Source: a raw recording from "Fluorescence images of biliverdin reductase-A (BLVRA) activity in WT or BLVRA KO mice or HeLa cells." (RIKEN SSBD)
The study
SV40 large T-immortalised mouse embryonic fibroblasts from wild-type or Blvra-/- mice express the near-infrared calcium indicator NIR-GECO1, which needs biliverdin as chromophore; biliverdin reductase-A converts biliverdin to bilirubin. Cells of both genotypes were filmed before and after the calcium ionophore ionomycin in two independent experiments.

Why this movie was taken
It is one of the wild-type controls given 1 µM ionomycin, for comparison with the knockout. One confocal plane, 20x, two panels of one field. Left, grey: NIR-GECO1 (635 nm excitation), an inverse indicator that dims when calcium rises; weak signal may include autofluorescence. Right, green: free EGFP (488 nm), an expression reference, not a calcium sensor. 30 unevenly spaced frames, 0 to 916 s; 1.242 µm/pixel, panel about 623 µm wide. Addition time is not recorded; it is inferred between the third and fourth frames (48-88 s), where the field jumped 15 µm. The jump was corrected by shifting and cropping, but focus may have changed. Images are lightly smoothed, with fixed contrast per channel and no bleach correction; the brightest EGFP pixels saturate.

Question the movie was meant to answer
Does NIR-GECO1 signal in wild-type fibroblasts change around and after ionomycin addition, and how does it compare with EGFP in the same cells?

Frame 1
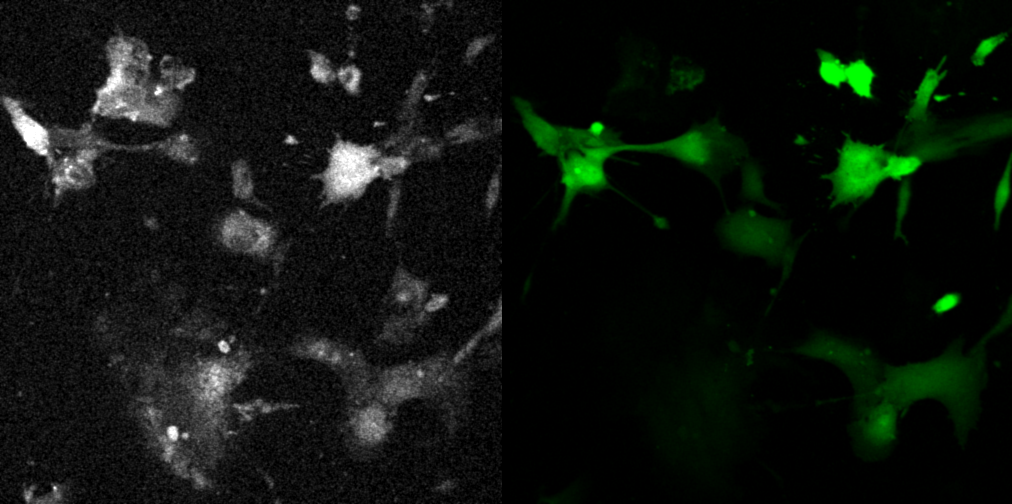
These immortalised fibroblasts are in their pre-ionomycin state, when cytosolic calcium should be low and NIR-GECO1 correspondingly bright. Fibroblasts generally hold resting calcium near 100 nM by pumping it out across the plasma membrane and into the ER. NIR-GECO1 couples a calmodulin-based calcium switch to a biliverdin-binding fluorescent protein, so its brightness depends on calcium, on sensor expression and on how much sensor has captured biliverdin. Heme oxygenase makes biliverdin, and BLVRA, intact in these wild-type cells, reduces it to bilirubin, probably limiting the chromophore supply. Ionomycin will carry calcium across membranes, from the medium and internal stores, testing whether the available holo-sensor can dim.

The cells vary widely: some are broad and flat, others spindle-shaped or compact, and EGFP fills their bodies and thin processes. The spiky fibroblast carries strong signal in both channels, but a neighbouring compact pair saturates EGFP with only moderate NIR-GECO1 signal, while a cell cluster and a large spread cell have near-infrared signal with little EGFP. EGFP therefore does not predict near-infrared brightness; sensor expression, biliverdin loading, calcium or autofluorescence could differ. One frame cannot separate these, so each cell's own baseline is the useful comparison.

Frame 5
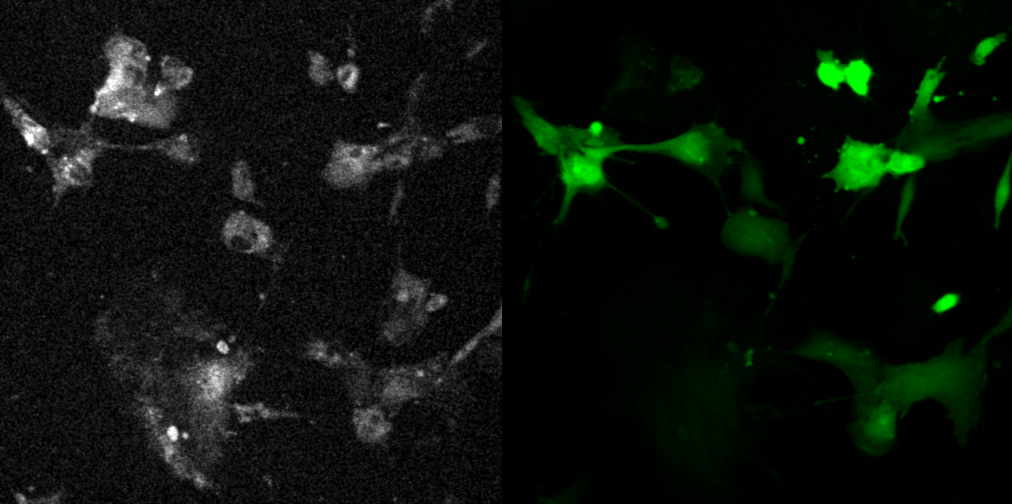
Ionomycin has probably flooded the cytosol with calcium, and the biliverdin-loaded NIR-GECO1 responds by dimming. Nearly all the EGFP-expressing cells hold steady through the third frame and are dimmer by the fourth, across the inferred addition. The spiky fibroblast loses about two thirds of its near-infrared signal, the bright spindle cell about half, and most others 10-35%. Three small EGFP-filled fragments, one of them the bead on the long tail of the branched cell beside the spindle cell, lose 85-95%, so the sensor can switch almost fully off where few organelles add background. EGFP does not fall with it and rises by about 5% in most cells, so sensor loss or leakage is unlikely. The abrupt step also argues against gradual bleaching; a focus shift may contribute, but should not dim one channel this deeply.

The rounded fibroblast now shows a dark nucleus within a granular perinuclear signal. Nuclear calcium usually follows cytosolic calcium, so the diffuse sensor has probably dimmed there too, unmasking calcium-insensitive fluorescence, though refocusing could sharpen this. The EGFP-poor cluster and large spread cell hardly change, which favours autofluorescence among the earlier explanations. The spiky cell's EGFP outline also loses several spikes, perhaps through calcium-driven contraction or refocusing.

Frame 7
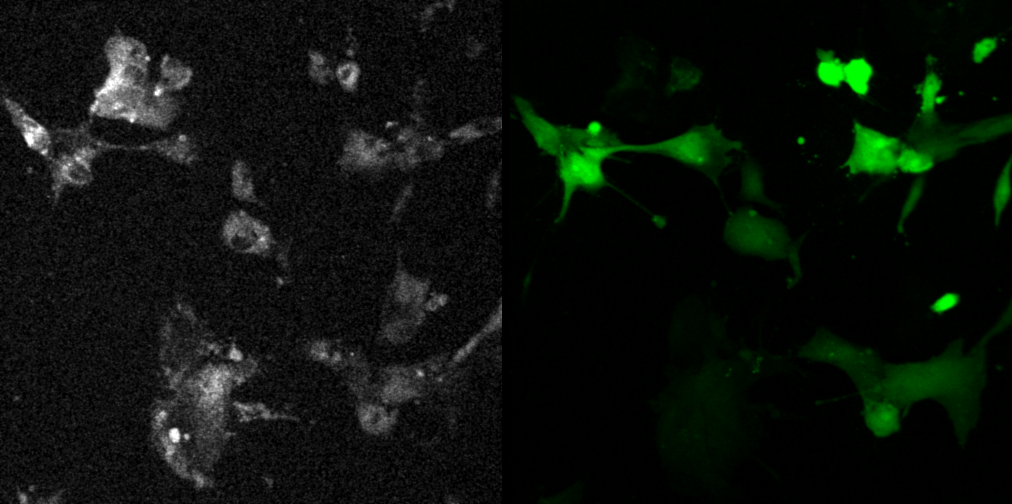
The fibroblasts are now pulling in their margins, probably because sustained calcium activates myosin II through calmodulin and myosin light-chain kinase [PMC10031086] while calpain loosens adhesions. The large spread cell withdraws its thin lamella by about 80 µm in roughly a minute, mostly after 158 s, leaving a compact body with a bright rim. That is far too fast for ordinary migration. The spiky cell loses its outer spikes and draws in to straight, taut edges, the rounded cell's long tail shortens and curls, the small round cell below the broad body pulls in its skirt, and the upper process beside the spiky cell breaks into lumps and beads. The broad body keeps its outline, so drift or refocusing alone cannot explain this, and it strengthens contraction as the reason for the earlier spike loss.

NIR-GECO1 keeps dimming in several cells while their EGFP stays bright: the spiky cell, the compact pair and the compact oval cell all fall further, whereas the spindle cell already reached its low level at the first step. Calcium entry, or its approach to sensor saturation, probably takes minutes in some cells. The spread cell apparently responds without clear dimming, consistent with autofluorescence, although thickening could mask a fall.

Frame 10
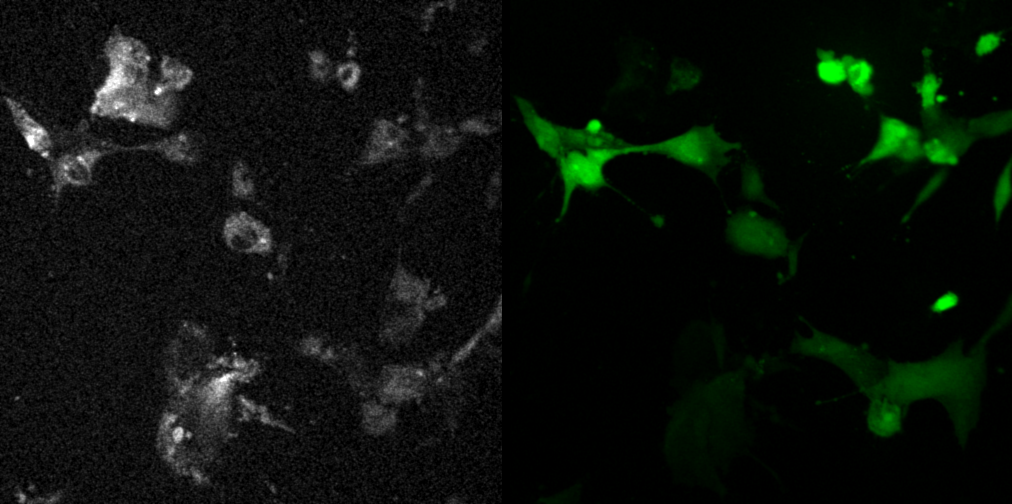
The spiky fibroblast is still contracting, and one cell of the EGFP-bright compact pair has probably lost membrane integrity. In the spiky cell, the margin facing open space pulls in by roughly 20-30 µm over the 94 s. A corner stays anchored and is drawn into a thin, bead-tipped tail, as expected if actomyosin tension releases some adhesions before others. The large spread cell's upper lobe also keeps shrinking, but more slowly than before.

In the pair, EGFP in one cell falls abruptly between 253 and 284 s from saturation to an uneven ring, while its touching partner stays saturated. A focus shift should affect both, so free EGFP is probably escaping through a ruptured membrane; a faint haze around the pair, first detectable at 253 s, fits this. Calcium overload can damage membranes this way, and saturation could hide the start. A small EGFP-filled fragment between the spiky cell and the fan-ended process vanishes in the same interval, by rupture or by detaching. The leaking cell's ring-like near-infrared signal persists, so much of it is probably retained sensor or autofluorescence, and EGFP is no longer a stable reference there.

The compact oval cell's NIR-GECO1 has meanwhile sunk to less than half its start under nearly steady EGFP, a much slower response than the spindle cell's single step.

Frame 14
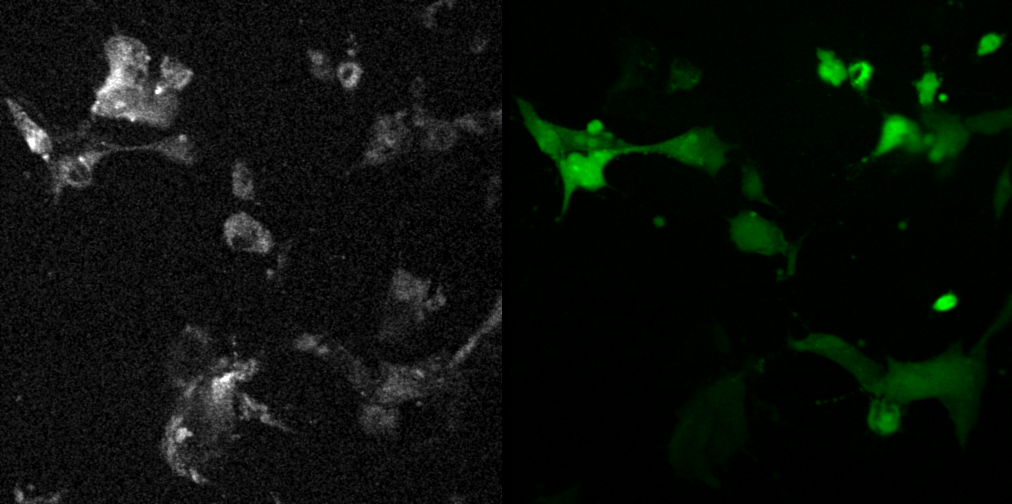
The fibroblasts are still shortening, now by losing their tethers, and membrane failure seems to be reaching more cells. The long tail of the branched cell beside the spindle cell thins and is gone by 347 s, yet its EGFP-filled bead stays in place. The spindle process below the cluster beside the spiky cell retracts mostly between 284 and 316 s and also leaves a bead. These beads are probably adherent fragments that resealed when actomyosin tension broke the tail, since they still hold free EGFP. The spiky cell draws in further but keeps its own short, beaded tail.

In the compact pair, the partner that stayed saturated becomes lumpy and visibly dimmer from 347 to 411 s, so its neighbour's EGFP loss was not an isolated event. A spindle cell at the field's edge fades steadily from about 284 s to a quarter of its EGFP by 411 s within a nearly unchanged outline, which suggests slow leakage rather than sudden rupture. The timing differs between cells while the bright compact oval cell stays constant, which favours individual leakage over bleaching, although lifting out of focus could contribute.

NIR-GECO1 shows no clear rebound, consistent with calcium staying high.

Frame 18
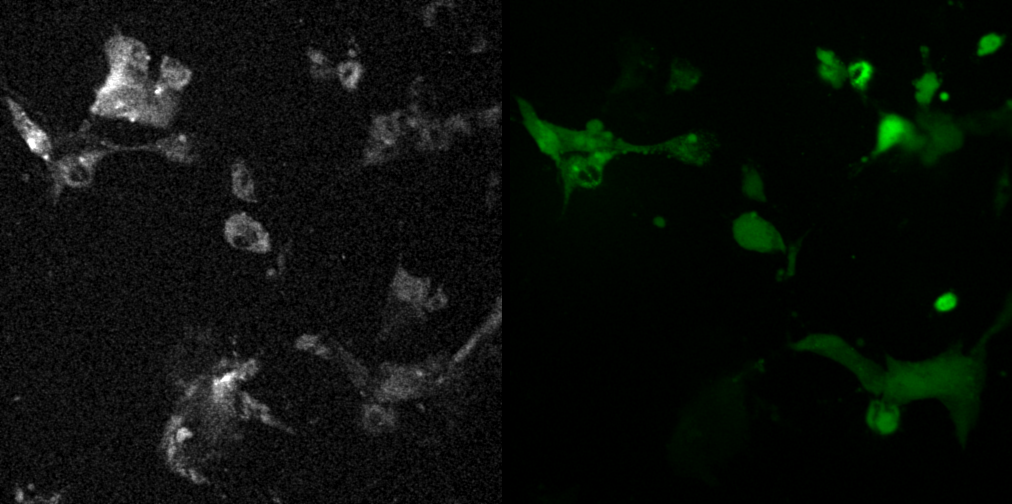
The branched fibroblast beside the spindle cell has probably now lost its membrane barrier. Its EGFP falls only slightly through 474 s, weakens at 505 s as a faint haze appears beside the cell, and by 537 s leaves a dark nucleus inside a thin, uneven rim. Free EGFP normally fills both cytosol and nucleus, so emptying both points to escape rather than contraction. The fan-ended process joined to it fails earlier: its smooth lamella fades mostly between 411 and 442 s, leaving granular remnants on a beaded neck. The compact pair's partner dims further, the bead left by the spindle process empties by 505 s, and the compact oval cell, steady until now, loses about a quarter of its EGFP by 537 s. The spiky cell stays bright, and the rounded fibroblast even brightens as it draws in, which argues against bleaching as the cause of these losses.

The branched cell's perinuclear NIR-GECO1 ring survives this escape with little change. Much of that signal is therefore probably autofluorescence or immobilised sensor, so the earlier dimming may understate how far its soluble sensor responded. The large spread cell's upper lobe also fades in the near-infrared, through retraction, leakage or loss of focus.

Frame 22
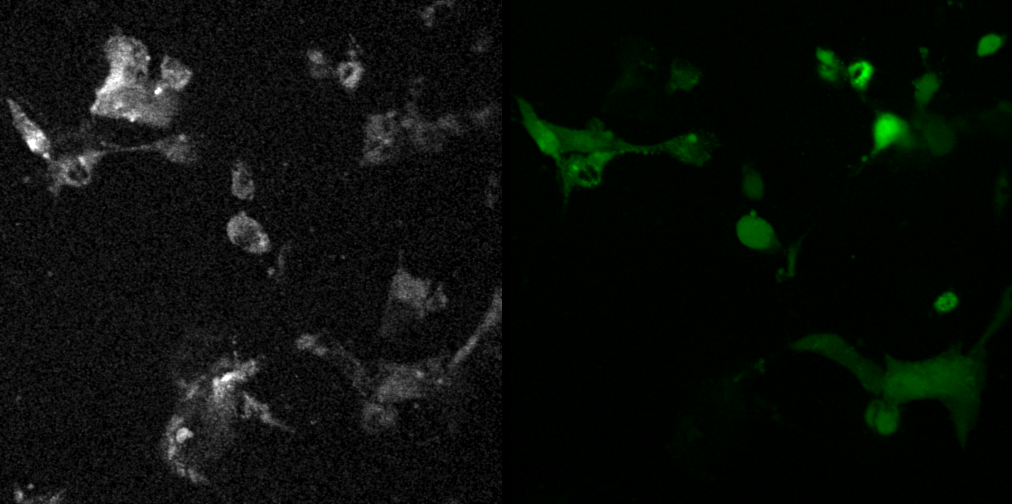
Membrane failure is probably still spreading through cells and detached fragments, while contraction continues more slowly. The compact oval fibroblast, which held steady until about 470 s, now loses more than half of its remaining EGFP and becomes speckled with dark holes by 663 s. Partial leakage around swollen organelles that exclude EGFP would explain this, but neither is resolved here. The branched cell's leftover bead fades over about two minutes, so its membrane seal probably did not last. The bright bead beside the lobed cell disappears abruptly between 600 and 632 s, by rupture or by detaching. The lobed cell and the blurred cluster beside the spiky cell also lose EGFP, more gradually.

The spiky cell keeps its EGFP and rounds from a triangle towards a drop shape on its tail. The rounded fibroblast also keeps its EGFP, again arguing against uniform bleaching, but it draws in its pointed end and leaves a small bud standing out on its upper margin. Both changes are consistent with residual actomyosin tension.

NIR-GECO1 still shows no clear rebound. With membranes leaking, however, this no longer reports calcium cleanly, because lost sensor would also look dim.

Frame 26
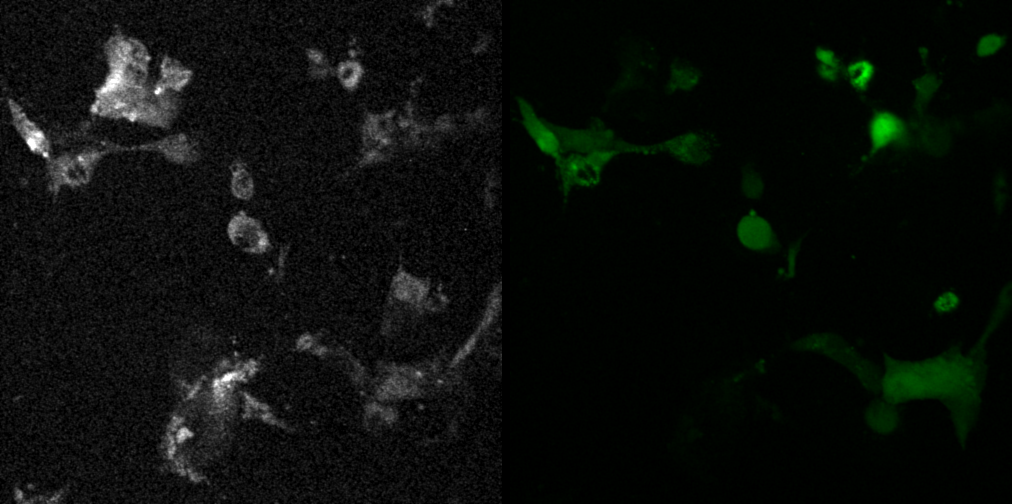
The fibroblasts have almost stopped contracting, while some still lose EGFP slowly. The rounded fibroblast draws in a little more at first, then keeps its outline and bud, and the branched cell's remnant and the large spread cell barely move. Myosin may have reached a balance with the remaining adhesions, or ATP may be running low in calcium-overloaded cells; the frames cannot tell these apart.

The EGFP losses are now gradual and uneven. The curved, elongated cell loses about half of its EGFP while the broad body it touches does not dim, and the small round cell below that body, the blurred cluster and the small cell above the rounded fibroblast also weaken. Slow leakage through partly damaged membranes would fit. The rounded fibroblast, which had been gaining brightness, now drops by nearly a fifth, and the spiky cell begins to dim slightly. The steady broad body leaves little room for bleaching, unless thickening offsets it. The compact oval cell stays speckled but intact in outline, its loss nearly over.

NIR-GECO1 is nearly unchanged, with no clear rebound. This remaining signal probably includes much autofluorescence or retained sensor, so its stability does not by itself show that calcium is still high.

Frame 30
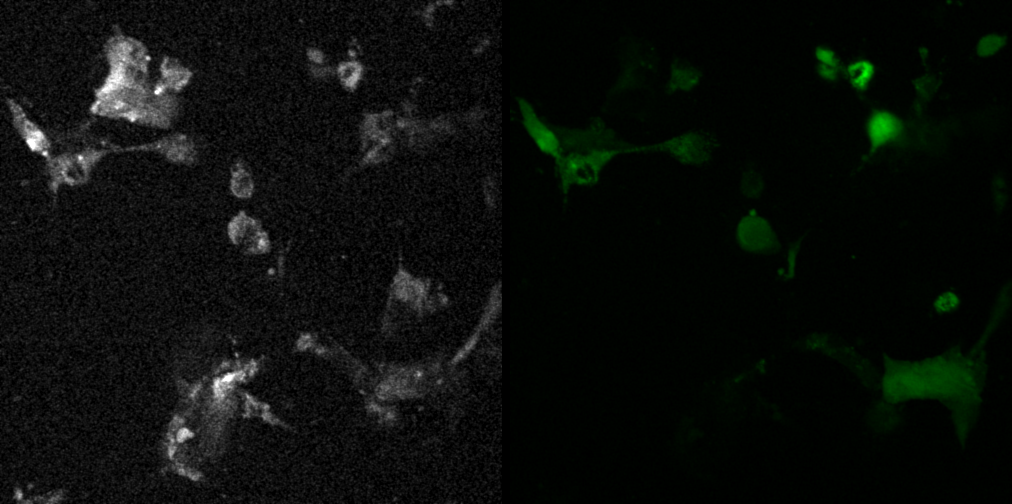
The fibroblasts have almost stopped changing shape, but slow membrane leakage probably continues and now clearly involves the rounded fibroblast. Its EGFP, which earlier notes used as evidence against bleaching, falls by about 40% from 790 to 916 s within an unchanged outline. Its small bud and the separate tail-like fragment beside it hold their signal, so uniform bleaching still fits poorly. The small cell above fades to a faint rim, the curved cell to granular remnants, and the small round cell below the broad body almost disappears in EGFP. The spiky cell, still bright, loses about a fifth. The broad body and the compact oval cell change little.

NIR-GECO1 persists in most of these fading cells and shows no general rebound. The compact pair's granular ring and the fan-ended remnant have brightened by roughly a fifth since about 540 s, but both had already lost much of their EGFP, so this is not clean evidence of calcium recovery. The clearest evidence for a calcium response therefore remains the early dimming across the inferred addition, seen in nearly all EGFP-expressing cells and without an EGFP fall. Later stability probably mixes retained sensor with autofluorescence. BLVRA's effect on chromophore supply cannot be judged without the knockout cells.

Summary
Wild-type fibroblasts normally keep cytosolic calcium low, so biliverdin-loaded NIR-GECO1 should start bright. Ionomycin lets calcium into the cytosol, and this inverse sensor should then dim. Nearly all EGFP-expressing fibroblasts dim abruptly between 48 and 88 s, the spiky cell by about two thirds and the bright spindle cell by about half, without a matching EGFP fall; the compact oval cell and the compact pair take minutes longer to reach their low level. The cells then contract, probably through calcium-driven myosin: the large spread cell withdraws its lamella by about 80 µm, mostly after 158 s, and the spiky cell draws in by 411 s and rounds up more slowly, keeping a fine tail. EGFP loss, probably membrane leakage, begins in the compact pair at 253-284 s and reaches other cells at different times up to 916 s. The branched cell beside the spindle cell empties to a dark nucleus at 505-537 s, while the spiky cell stays bright and fades by about a third only after about 700 s. Shape change nearly stops after about 660 s.

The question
The movie answers partly. NIR-GECO1 falls in nearly all EGFP-expressing wild-type cells across the inferred addition (third to fourth frames, 48-88 s), and the spiky cell dims further by 190 s. EGFP holds or rises by about 5%, which supports a calcium response over bleaching or sensor loss. The most complete response is in small EGFP-filled fragments, which lose 85-95% of their near-infrared signal. The EGFP-poor cluster and large spread cell barely dim at that step, probably because much of their signal is autofluorescence. The focus may have changed at the same step and the addition time is unrecorded. In the other wild-type movie and three knockout movies, EGFP-bright cells also dim, sometimes only several frames after the jump, so the jump itself does not lower the signal; none is a vehicle control. Later the channels diverge the other way: EGFP falls in many cells while NIR-GECO1 stays nearly flat (411-916 s), so EGFP becomes a poor reference. No general rebound appears. BLVRA's effect on brightness cannot be judged from these movies, because each has its own contrast.

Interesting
1. Fibroblasts lose EGFP at different times and rates: abruptly in one cell of the compact pair, slowly in the curved cell, and not at all in the broad body it touches. In two of the knockout movies EGFP-bright cells fall only about 10% over 9-11 minutes, so ionomycin does not always cause this. Calcium overload may overwhelm membrane repair unevenly. I am fairly confident of leakage, less so of its cause. An impermeant DNA dye, calcium-free medium and a vehicle control would test it.

2. The branched cell keeps a granular near-infrared ring around its nucleus after its free EGFP escapes, while the bead on its tail had lost nearly all near-infrared signal at the first step. The ring could be trapped sensor or organelle autofluorescence; I cannot tell which. Sensor-free cells, added biliverdin, and deliberate permeabilisation with calcium chelation would separate them.

3. The large spread cell and the spiky cell retract strongly, while the broad body holds its outline; the tail of the branched cell and a spindle process break and leave EGFP-filled beads, which later empty. Adhesion strength or calcium load may set the difference. I am sure of the contraction and moderately sure of myosin's role. Myosin, calpain or MLCK inhibitors, with labelled adhesions, would test this.

